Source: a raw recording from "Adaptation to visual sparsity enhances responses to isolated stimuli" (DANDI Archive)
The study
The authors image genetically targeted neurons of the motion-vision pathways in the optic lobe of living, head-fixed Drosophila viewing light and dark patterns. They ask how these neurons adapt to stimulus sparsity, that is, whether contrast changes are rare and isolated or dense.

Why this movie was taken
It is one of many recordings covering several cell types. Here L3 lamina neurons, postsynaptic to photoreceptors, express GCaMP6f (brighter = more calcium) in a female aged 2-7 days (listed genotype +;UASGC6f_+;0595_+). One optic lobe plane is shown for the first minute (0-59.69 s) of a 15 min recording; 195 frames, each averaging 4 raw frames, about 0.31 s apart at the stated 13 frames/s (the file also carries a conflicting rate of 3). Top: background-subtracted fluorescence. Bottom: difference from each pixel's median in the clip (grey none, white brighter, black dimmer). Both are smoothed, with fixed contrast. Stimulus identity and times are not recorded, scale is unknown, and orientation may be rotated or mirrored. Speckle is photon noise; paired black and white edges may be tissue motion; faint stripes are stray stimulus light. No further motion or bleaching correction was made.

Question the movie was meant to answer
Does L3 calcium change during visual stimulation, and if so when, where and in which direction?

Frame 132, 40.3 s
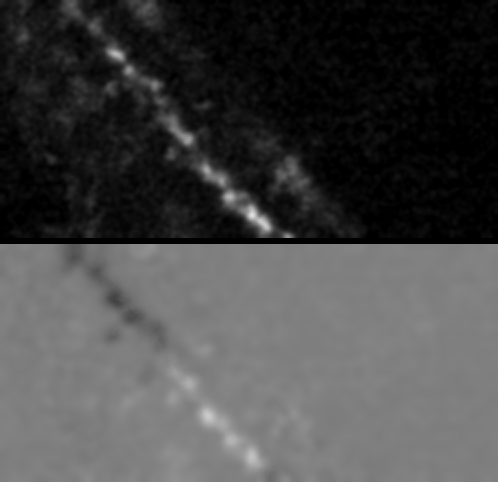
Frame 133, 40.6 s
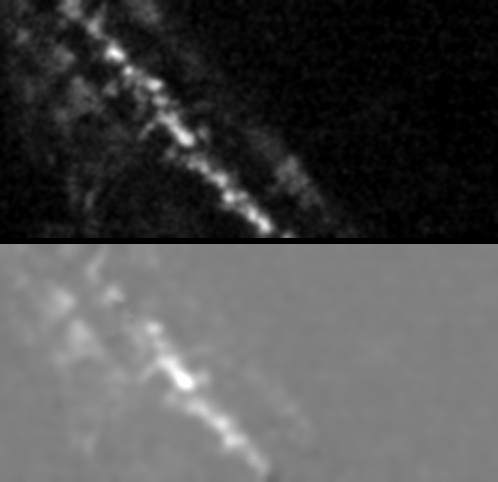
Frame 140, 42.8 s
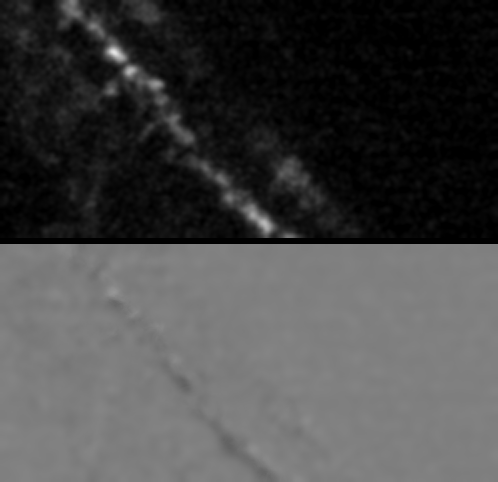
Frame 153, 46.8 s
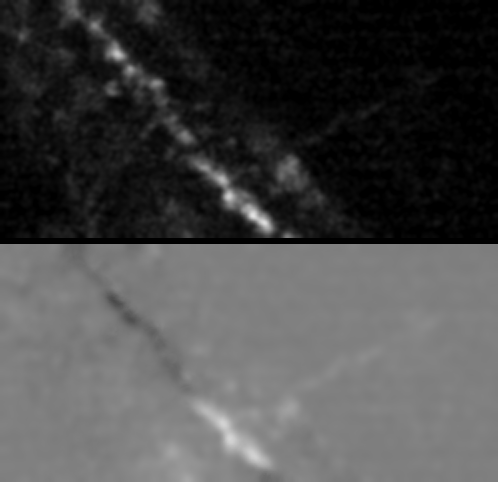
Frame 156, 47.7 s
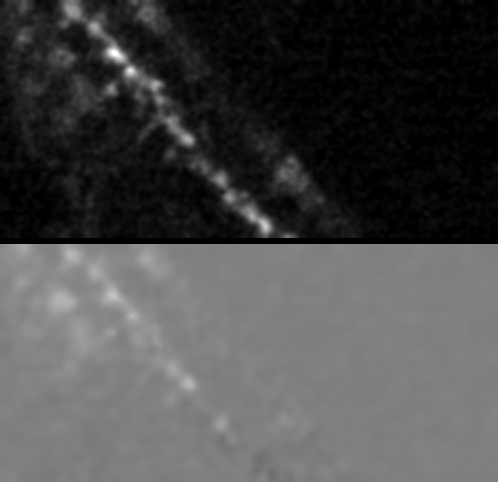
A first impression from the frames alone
A calcium dip travels ahead of each calcium wave. Seen: at 40.3 and 46.8 s the terminals not yet reached are clearly below median while the leading group is high. At 57.2 s the patch side is low, and at 57.5 s only its last unreached terminals remain low, so the dip keeps just ahead of the front and reverses with it. The row is also unusually low at 27.1 s, before the first wave. The far diffuse tissue is quiet at 40.3 s, so its activity is not needed for the dip. Inference: lateral (surround) inhibition from columns that have just dimmed, or a brighter flank ahead of the dark border. If neural, L3 terminals would sharpen a moving dark edge before it arrives.

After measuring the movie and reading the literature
Dip before each calcium wave is mostly baseline
In a fly visual neuron, the darkening that seems to run ahead of each calcium wave is mostly a raised reference level; only one of eight waves in two flies has a dip beyond every comparison made, and its cause is untested.

The decisive tests, alignment to the stimulus log and unaveraged frames, could not be run. What can be measured does not support a dip ahead of each wave.

L3 cells raise calcium when the scene darkens and lower it when it brightens (PMC8967382). Here they follow a flicker for about 23 s, rest, then show four waves sweeping along the row, two in each direction. Are terminals not yet reached pushed down before each wave?

Mostly they only look so. The lower panel subtracts each pixel's median over a minute that begins with a strong flicker response, so resting cells sit below it: by 15% here and 26% in a second fly. When one half of the row lights up, the resting half looks black. Swapping in the resting level shrinks frame 153 from -19% to -1%, and frames 187 and 188, the chief evidence that the dip travels, from -23% and -10% to -8% and -4%, within the range of quiet frames.

A small effect may survive. Before the second wave, unreached terminals fall 16% below the preceding rest, beyond every quiet window, in 6 of 6 bins. That is 1 of 8 waves over two flies. Three others reach the smallest possible p in whole-row windows but not in all three nulls: the first wave here, where a blob control falls too, and waves 2 and 4 in the second fly. The fourth wave here is marginal and coincides with tissue shift; the remaining three show no clear dip. These tests are uncorrected.

The cause is untested. A light part of the moving pattern would lower L3 calcium directly, and a stray-light proxy rises with the second wave in both flies, marginally in this one. But it does not rise before the fourth wave in either fly, and a first version of the proxy was weaker. A uniform luminance step, noise or a surround remain possible. A surround acting on every dark edge should appear before every wave; it does not, although the clip has limits. Each displayed frame averages four raw frames, and fronts cross the row in two to four frames, so a dip shorter than 0.3 s could be blended into the rise. The excerpt itself creates the main illusion, because it includes the flicker in the median.

The nearest result opened is in L2, a sister cell, where a light flash causes a dip then a rise (PMC7485980). What is left as new is at most a weak, unexplained dip before some sweeps. Of the source paper only the abstract could be read. Edge sharpening by L3 is not shown.

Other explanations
Noise: with eight uncorrected tests, waves other than main wave 2 could be chance. About 40% for the residual apart from that wave.
Lateral (surround) inhibition: predicts a dip before every dark front. Absent in main wave 3 and second-fly waves 1 and 3 beyond noise. Against this rejection: fronts cross the row in 2-4 displayed frames, so a dip shorter than 0.3 s would be averaged with the rise. About 15-20% given a real residual.
Uniform luminance step before a sweep: fits row-wide dips at frame 131 and second-fly 127-128. About 20% given a real residual.
Motion or focus: main wave 1 is shared with the blob; main wave 4 coincides with the largest nearby shift; second-fly wave 4 has blob -6%. Does not explain frame 132. The blob itself brightens with waves (+13% at 132), so it is an imperfect control.
Background over-subtraction: dark-field means change by a few raw units against row medians of 300-1000. Rejected. Saturation: at most 0.2% of pixels. Rejected.

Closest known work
Nearest: PMC7485980 (opened at passages): L2 terminals with GCaMP6f answer a light flash with a calcium decrease, then a large sustained increase. Same: dip then rise in a sister lamina neuron. Differs: L2, light flashes.
PMC8967382 (opened at passages): L1-L3 hyperpolarise to light onset and depolarise to light offset. Same polarity; no pre-front dip seen in those passages.
PMC8371135 (opened at passages): Tm9, described as receiving L3 input, responds negatively to narrow bright bars and has centre and surround components. Downstream cell.
PMC13211874 (opened at passages): proposes C2 feedback may set the inhibitory surround of several lamina and medulla neurons. No L3 edge dip in those passages.
Left as new: at most a weak dip in L3 before some sweeps, cause unknown.

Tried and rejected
Tests the claim needs but that could not be run: alignment to the stimulus log (not in the file), unaveraged 13 Hz frames, and a block of inhibition. Mi1 as a light detector: different sequence. Stripe amplitude as a light meter: too noisy. Light proxy: a first version averaged two dark regions and was weaker (main wave 2 z up to 1.6); the upper region with spots masked was chosen after seeing this. The first z values (-2.9 for wave 2, -2.7 for wave 4) used 11-12 baseline frames; the sliding-window test is stricter and weakened wave 4. Bins of about 20 display px, not single terminals.

